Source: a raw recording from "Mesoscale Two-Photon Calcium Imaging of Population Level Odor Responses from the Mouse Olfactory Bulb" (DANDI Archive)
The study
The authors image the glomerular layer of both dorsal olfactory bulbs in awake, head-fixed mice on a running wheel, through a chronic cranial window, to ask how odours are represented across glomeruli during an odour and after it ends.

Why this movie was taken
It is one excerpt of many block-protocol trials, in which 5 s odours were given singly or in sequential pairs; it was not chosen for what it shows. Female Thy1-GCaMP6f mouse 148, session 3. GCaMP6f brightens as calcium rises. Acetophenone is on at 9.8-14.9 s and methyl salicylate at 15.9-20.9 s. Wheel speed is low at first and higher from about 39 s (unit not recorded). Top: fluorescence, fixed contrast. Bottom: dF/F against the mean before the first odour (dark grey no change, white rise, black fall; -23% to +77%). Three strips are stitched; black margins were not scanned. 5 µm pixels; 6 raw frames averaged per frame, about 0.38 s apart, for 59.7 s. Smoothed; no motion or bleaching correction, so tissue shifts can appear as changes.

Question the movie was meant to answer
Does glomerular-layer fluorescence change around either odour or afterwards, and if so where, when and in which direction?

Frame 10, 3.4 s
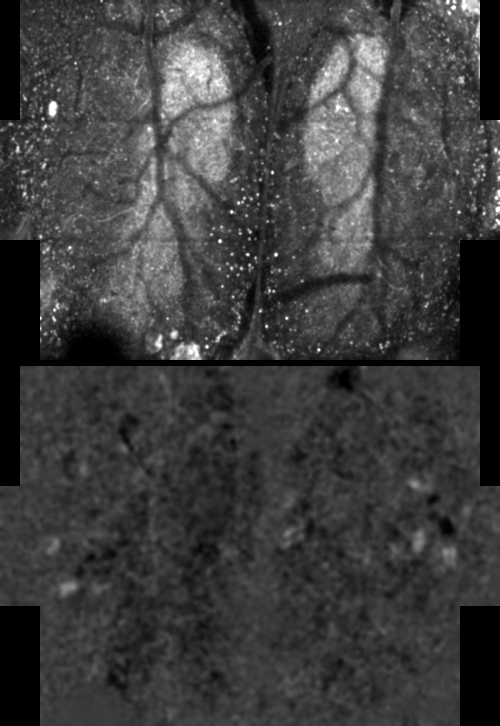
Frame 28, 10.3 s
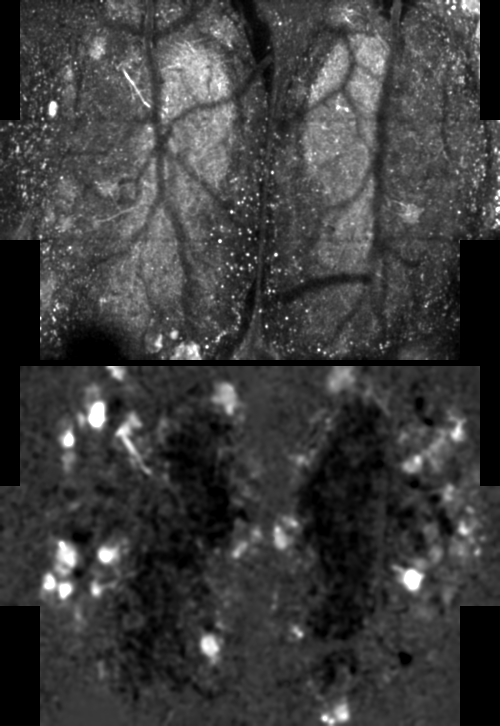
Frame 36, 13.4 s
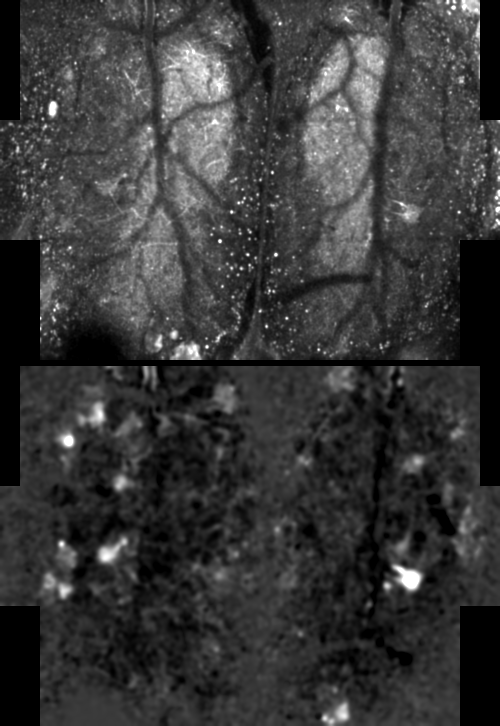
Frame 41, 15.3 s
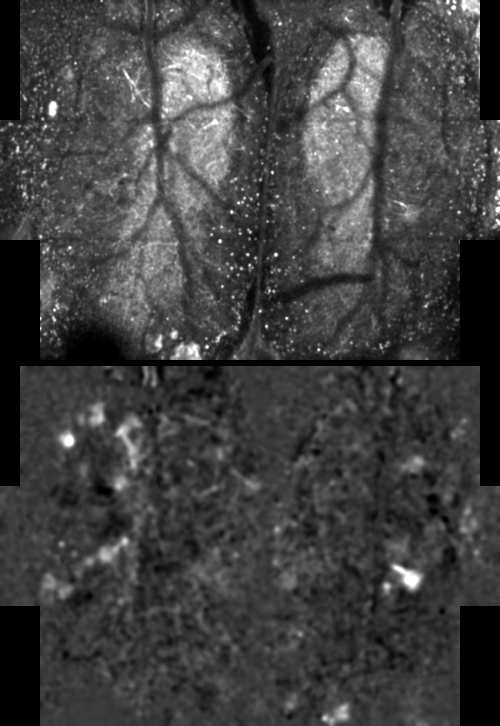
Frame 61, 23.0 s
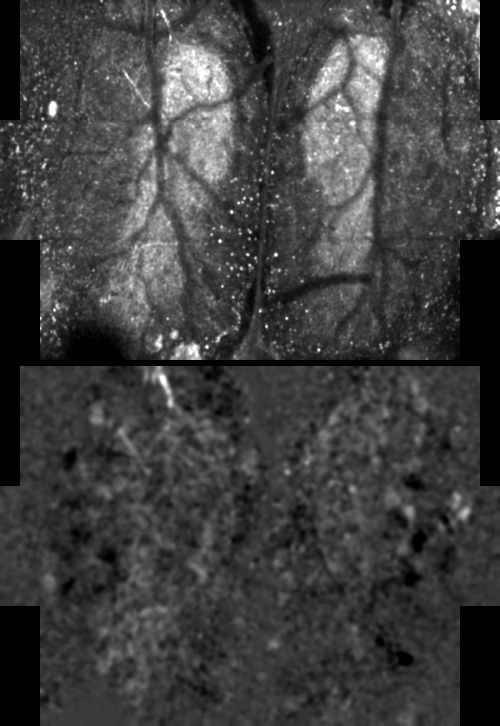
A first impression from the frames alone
Large, fast, reversible fall of the medial neuropil during acetophenone in both bulbs. Frames: both medial neuropil fields are near baseline at 10.0 s, about 14% below at 10.3 s, stay below through the odour, and are back at baseline at 15.3 s. Midline puncta hold still at onset, so displacement explains the first step poorly. The fall fills the medial territory rather than tracing edges. Inference: odour removes ongoing calcium from a dense dendritic field, through interneuron inhibition or reduced sensory drive. Methyl salicylate gives only about a third of this, so the effect depends on the odour or on its order.

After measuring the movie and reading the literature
Acetophenone dims medial tissue in both bulbs
In one trial of one mouse, the bright medial tissue of both olfactory bulbs dimmed by about 12% while acetophenone was on and recovered at once, and it dimmed less, without clear recovery on one side, in the only other acetophenone trial available; less ongoing activity in output-cell branches is the likely but untested cause.

Three tests the interpretation needs could not be run: blank air, reversed odour order, and a depth series or calcium-independent channel. What follows is a confirmed observation with an inferred cause.

In the bright medial tissue of both bulbs, fluorescence goes from -2.0 and -3.8% (left, right) at 9.95 s to -11.5 and -14.7% at 10.33 s, averages about -12% during acetophenone, and is at baseline by 15.31 s. With vessels excluded it is unchanged, and 125 of 130 tiles fall by more than 5%. Single-frame jumps nearly as large occur elsewhere, but no window of the same length outside the odours averages below -1.6%. Lateral and midline tissue change little on average, though some tissue just lateral to the masks falls by 7-11%.

Artefacts explain part at most. Tissue moves sideways by 0.05 pixel or less at onset; the visible shift comes after 27 s. Fine structure dims with the mean, but its match to baseline drops somewhat at onset, and fluctuations before the odour and an overshoot after it are shared with other tissue. A small axial or breathing-related component is therefore possible. Over large vessels a slower, deeper fall (-23.5% at 13 s, dipping again at 18.4 s) suggests a rise in blood volume; it is too slow to make the neuropil step. Frame averaging limits the timing to about 0.38 s but cannot make the plateau.

The repeat is weaker. In 1 of 1 other acetophenone movie, same mouse, both fields fall by only 3-4% (5-7% at first); 28 of 55 and 12 of 52 tiles pass -5%, and the right field does not recover at offset. In 0 of 4 movies of other mice and odours is there a comparable fall, but mouse and odour differ together. Methyl salicylate gives about a third here, partly shared with lateral tissue, and always came second, so odour and order are confounded.

The likeliest cause is reduced ongoing calcium in mitral/tufted dendrites, about 70%. The external plexiform layer is inferred from texture and the flat plane. Inhibition and reduced glutamate drive cannot be told apart; published work supports either.

The source paper reports suppression and rebound in glomerular regions; I found no account of this medial field in the passages read, and figures could not be seen. The nearest paper, PMC8275716, already shows odour-evoked decreases of pooled mitral/tufted calcium in awake mice. What remains possibly new is the fast, bilateral, territory-wide shape, clear in one trial.

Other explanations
1. Reduced sensory or glutamate drive rather than interneuron inhibition: both fit and neither was tested; I split them about equally. PMC8059884 found suppressive calcium nearly always with reduced glutamate and no evidence of widespread inhibition around excited glomeruli; PMC11908152 finds suppression growing with excitation.
2. Blood volume, about 12% as main cause, likely as an addition. For: over large vessels the fall reaches -23.5% at 13 s, recovers slowly, and dips again at 18.4 s. Against: with vessels excluded the fall is unchanged (-12.4, -12.2%), and neuropil steps down and up within a frame while vessels are still at -7.4%. Dilation not shown: widths disagreed between segments.
3. Axial movement or breathing-related shift, about 13%. For: shared pre-odour fluctuations and overshoot, drop in pattern correlation. Against: the pattern is kept about as well as in later quiet frames (R 0.917 v 0.917, L slightly worse 0.906 v 0.931), and lateral and midline means hold.
4. Valve or flow effect, about 5%. Against: 0 of 4 movies from other mice show it, but mouse and odour differ too.

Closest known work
Nearest: PMC8275716 (opened at passages): photometry of GCaMP6s mitral/tufted cells in awake mice; odours often lower pooled calcium with spike rate, and decreases outnumbered increases. Same sign in a pooled signal; no spatial map. Left as possibly new: the shape, a fast, bilateral, territory-wide fall outside glomeruli, seen clearly in one trial.
PMC13066794 (opened, source): same data; odour-time suppression and rebound of glomerular ROIs, not of the medial field.
PMC8059884 (opened at passages): suppressive calcium with reduced glutamate; weak suppressive glutamate signals on external plexiform lateral dendrites; no evidence of widespread surround inhibition. Differs in sensor and in having no broad fall.
PMC11908152 (opened at passages): awake mitral/tufted glomeruli, suppression grows with excitation; glomeruli only.
PMC3610170 (opened at passages): reduced spread along lateral dendrites in awake mice; not a fall below baseline across a field.
PMC13116878 (opened at passages): basal glomerular calcium in awake mice that could allow graded decreases; no such event shown.

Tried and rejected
Lateral shift: 0.05 px or less at onset. Display scaling or clipping: the linearised top panel and the dF/F panel agree within about 1%. Vessels making the fall: excluded, fall unchanged. Bleaching: signal returns at 15.3 s. Frame averaging and excerpting: six raw frames per frame limit timing to about 0.38 s and could hide sniff-rate detail, but cannot create a 4.6 s plateau; smoothing (0.9 px) and strip stitching cannot either, as it spans all strips; the single-trial excerpt can exaggerate size, as the weaker repeat suggests. Single-plane sampling can turn a small depth change into brightness, only partly excluded. Vessel width: inconsistent, not used. Frame-to-frame fluctuation falls during odour 1 (4.1 to 2.5 L) but also later and in control tissue, so it is no evidence of silenced activity. Glomerular rise leading the fall by a frame: mask includes a spontaneously bright dendrite, not claimed. Running: wheel nearly still until about 39 s (metadata).

